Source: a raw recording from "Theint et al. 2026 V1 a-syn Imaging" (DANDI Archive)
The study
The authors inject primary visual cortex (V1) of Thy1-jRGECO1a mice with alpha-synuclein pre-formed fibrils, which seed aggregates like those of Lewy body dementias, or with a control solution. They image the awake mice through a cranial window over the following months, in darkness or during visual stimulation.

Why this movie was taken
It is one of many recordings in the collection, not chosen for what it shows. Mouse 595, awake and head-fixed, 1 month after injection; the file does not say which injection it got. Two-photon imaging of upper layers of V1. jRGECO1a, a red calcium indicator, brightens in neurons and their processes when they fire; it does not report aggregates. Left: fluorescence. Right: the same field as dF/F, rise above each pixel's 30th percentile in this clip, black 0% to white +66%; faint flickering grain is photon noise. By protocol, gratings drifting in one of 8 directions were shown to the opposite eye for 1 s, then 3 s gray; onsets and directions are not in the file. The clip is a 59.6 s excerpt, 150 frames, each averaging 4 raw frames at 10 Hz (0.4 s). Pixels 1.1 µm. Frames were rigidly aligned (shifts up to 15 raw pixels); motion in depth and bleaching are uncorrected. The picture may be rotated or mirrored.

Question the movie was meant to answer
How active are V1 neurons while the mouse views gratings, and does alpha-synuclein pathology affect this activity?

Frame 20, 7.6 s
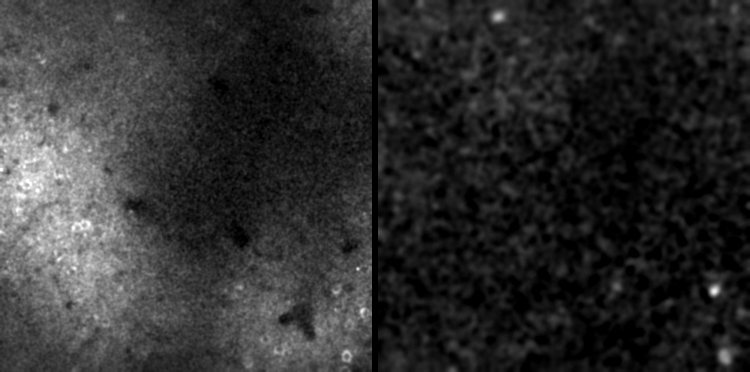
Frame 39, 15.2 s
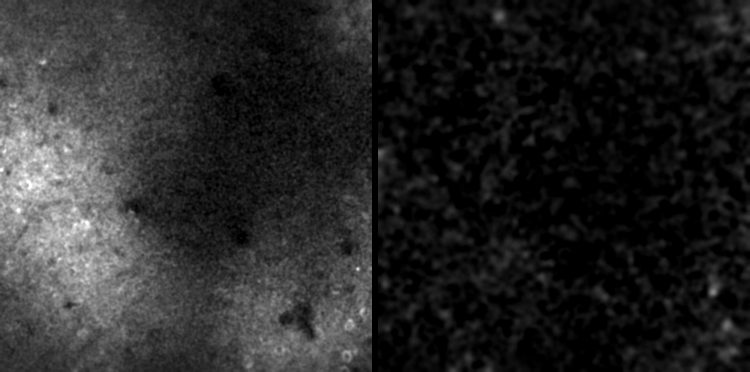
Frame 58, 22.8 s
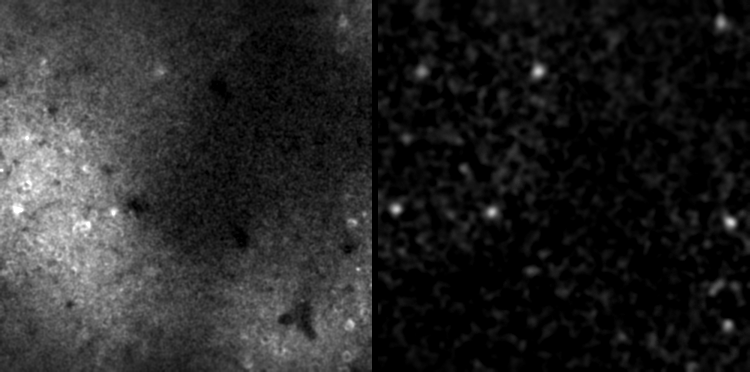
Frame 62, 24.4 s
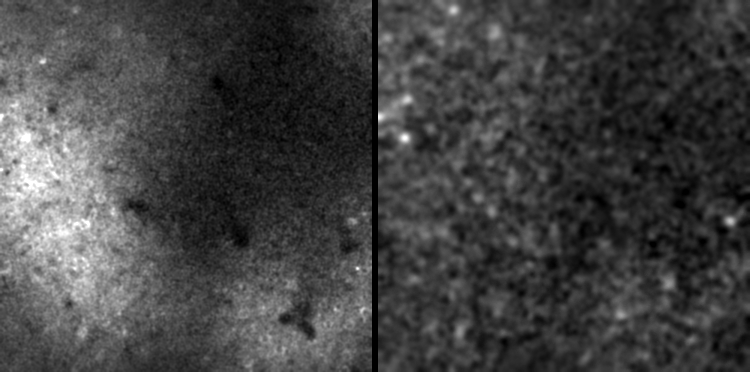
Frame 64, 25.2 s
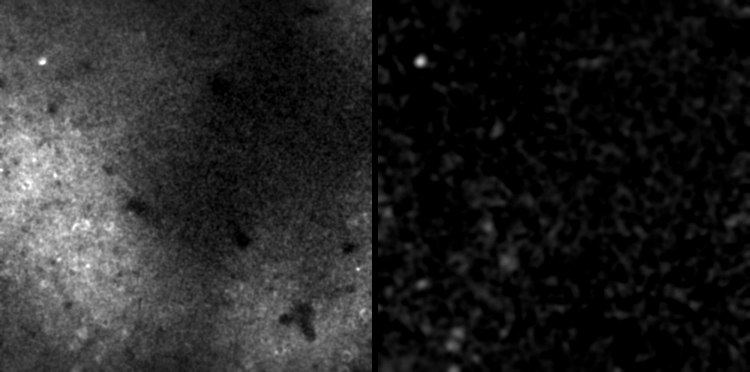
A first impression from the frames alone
A spatially separated set of neurons recurs together about 2-3 s after the grating beat, in the presumed gray interval. Seen: matching positions across the contact sheets, one cell by the small vessel gap is active at 22.0, 22.8, 23.6, 34.0, 42.4 and 50.8 s. The cell touching it is active at 6.8, 38.8, 42.4 and 54.8 s. These times fall about 2.0-3.6 s after a multiple of 4 s. An edge-group neuron several cell diameters away joins at 22.0, 22.8, 42.4, 54.4-54.8 s and weakly at 38.8 s. It also fires at 45.6 s (1.6 s after the beat) and, as an exception, at 32.0 s. In sampled frames 0-1.2 s after the beat the pair shows only weak traces, at 24.4 and 25.2 s. The notes treated these as scattered events and placed late firing only in two border cells near the branched vessel. Known: V1 contains OFF/rebound responses, grating-suppressed cells and recurring spontaneous ensembles. Inference: this may be a distributed late or gray-period ensemble active while the neuropil is mostly low. The sampled frames are a selected subset, so the phase preference needs the full trace.

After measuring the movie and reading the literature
Three visual neurons fire between gratings, not together
Three neurons in mouse visual cortex switched on mostly (21 of 24 times) in the inferred pause between moving stripes, but they did so on different trials no more often together than chance, so they do not form a recurring group.

What cannot be tested comes first: the file has no grating times, running or pupil record, and the clip holds 15 cycles. "Gray period" is therefore inferred, and cause is untested. The test for an ensemble was run and came out against it, as did the test for a general late-firing class.

All three cells exist and flash as compact somata, peaking at +30 to +59%. Of 24 onsets, 21 fall 1.6-3.6 s after a multiple of 4 s: A 4 of 6, B 7 of 8, C 10 of 10. Shuffling gives p = 0.003-0.007, but the reader chose these cells for firing late, and singly only B is below 0.05. The timing survives without neuropil subtraction.

They do not recur together. Late onsets coincide in all three on one trial of 15, where chance gives 1.24; A and B share one, chance 1.88. Trace correlations match whole-trial-shift controls. Nor is the neuropil simply low: it is climbing while these cells fire.

To find a clock I asked which period the cells follow. Locking peaks at 4.0 s in four of four grating movies and in neither of two black-screen movies. In the three 1-month grating movies one group switches on sharply, near phase 0 in this clip. Its trial pattern repeats after eight trials in mice 458 and 307 and weakly here, as eight directions in fixed order would give. I infer that this group marks the grating, and that 14 of the 24 onsets come over 1 s after its end, late for an offset response.

I first took A-C as members of a late group common to three mice. Its phase repeats between trial halves after neuropil subtraction, but the stricter count does not support it: 14 of 44 cells here are mostly late against 9.5 expected, with no significant excess in 458 or 307, and no excess here or in 307 without subtraction.

The data are single-plane frames averaged to 0.4 s. Averaging blurs phase by about one bin but cannot create a 2 s preference. Choosing three cells from a one-minute excerpt could exaggerate it. I used the fluorescence panel, so the display's dF/F baseline is not involved.

Gray-interval and ramping cells are already described in layer 2/3 of mouse V1 (PMC10849505) and in medial visual cortex (PMC13496207). Nothing new is left beyond the setting. The source paper could not be opened, and with the injection undisclosed, nothing bears on alpha-synuclein.

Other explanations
1. Spontaneous sparse firing, late phase by selection. For: A p=0.16, C p=0.073; no significant excess of late cells in any movie. Against: 21 of 24 onsets late, p 0.003-0.007 before selection; in main, cells late in half the trials put 35 of 42 held-out onsets late, 83% versus 45% for all events, but only 59% vs 42% in 458 and 51% vs 43% in 307, with black-screen 595 at 60% vs 46%. About 30%.
2. OFF/rebound response to grating offset. For: some onsets at 1.6-2.0. Against: 14 of 24 onsets at phase 2.4-3.6, over 1 s after inferred offset. About 15%.
3. Neuropil-subtraction artefact. For: the late group's mean without subtraction largely follows neuropil, and its excess vanishes. Against, for A-C only: peaks +30-59% against neuropil swings of about 5%, same phase at coefficient 0. About 3% for A-C; serious for the class.
4. Distributed recurring ensemble: overlap at chance, 1 triple trial versus 1.24 expected. About 5%.
5. Clock reversed (sharp group is OFF). Against: late-group activity spans about 2 s, longer than the grating; only the sharp group shows the 8-trial repeat. About 5%.
6. Locomotion, pupil or arousal: not testable.

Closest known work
PMC10849505 (opened), nearest by area: layer 2/3 of mouse V1; one subpopulation active about 300 ms after gray onset, another ramping to the end of the 800 ms gray period, already before training. Differs: sequence stimuli, shorter gray.
PMC13496207 (opened), nearest by response type: layer 2/3 of medial visual cortex (PM) and PPC, 0.2 s audio-visual stimuli, gray intervals 0.5-2.5 s; stimulus-inhibited 'ramp-up' cells include 17-24% of excitatory visual-cortex neurons in the main paradigms, explained as intrinsic and not predictive. Differs: area, sound, GCaMP8f.
What is left as new: nothing established; only the setting (1 s drifting gratings, 3 s gray, jRGECO1a).
Not opened: PMC4537103 (rebound depolarisation in V1); PMC7043888 (VIP and excitatory dynamics).

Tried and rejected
Screen light leak as a stimulus clock: the 4 s modulation is multiplicative (7-9% in dim and bright tissue, generally smaller in absolute terms in vessel lumens). Common stimulus onset in recording time: population phases disagreed between movies. Population-mean period scan: no clear 4 s peak; the per-cell scan had one. Motion as the cause of locking: focus flat by phase. Edge cell on the right (352,221) as the third cell: did not match the reader's times, no lock. My first reading, a late class general to three mice: dropped after the large-event null test.

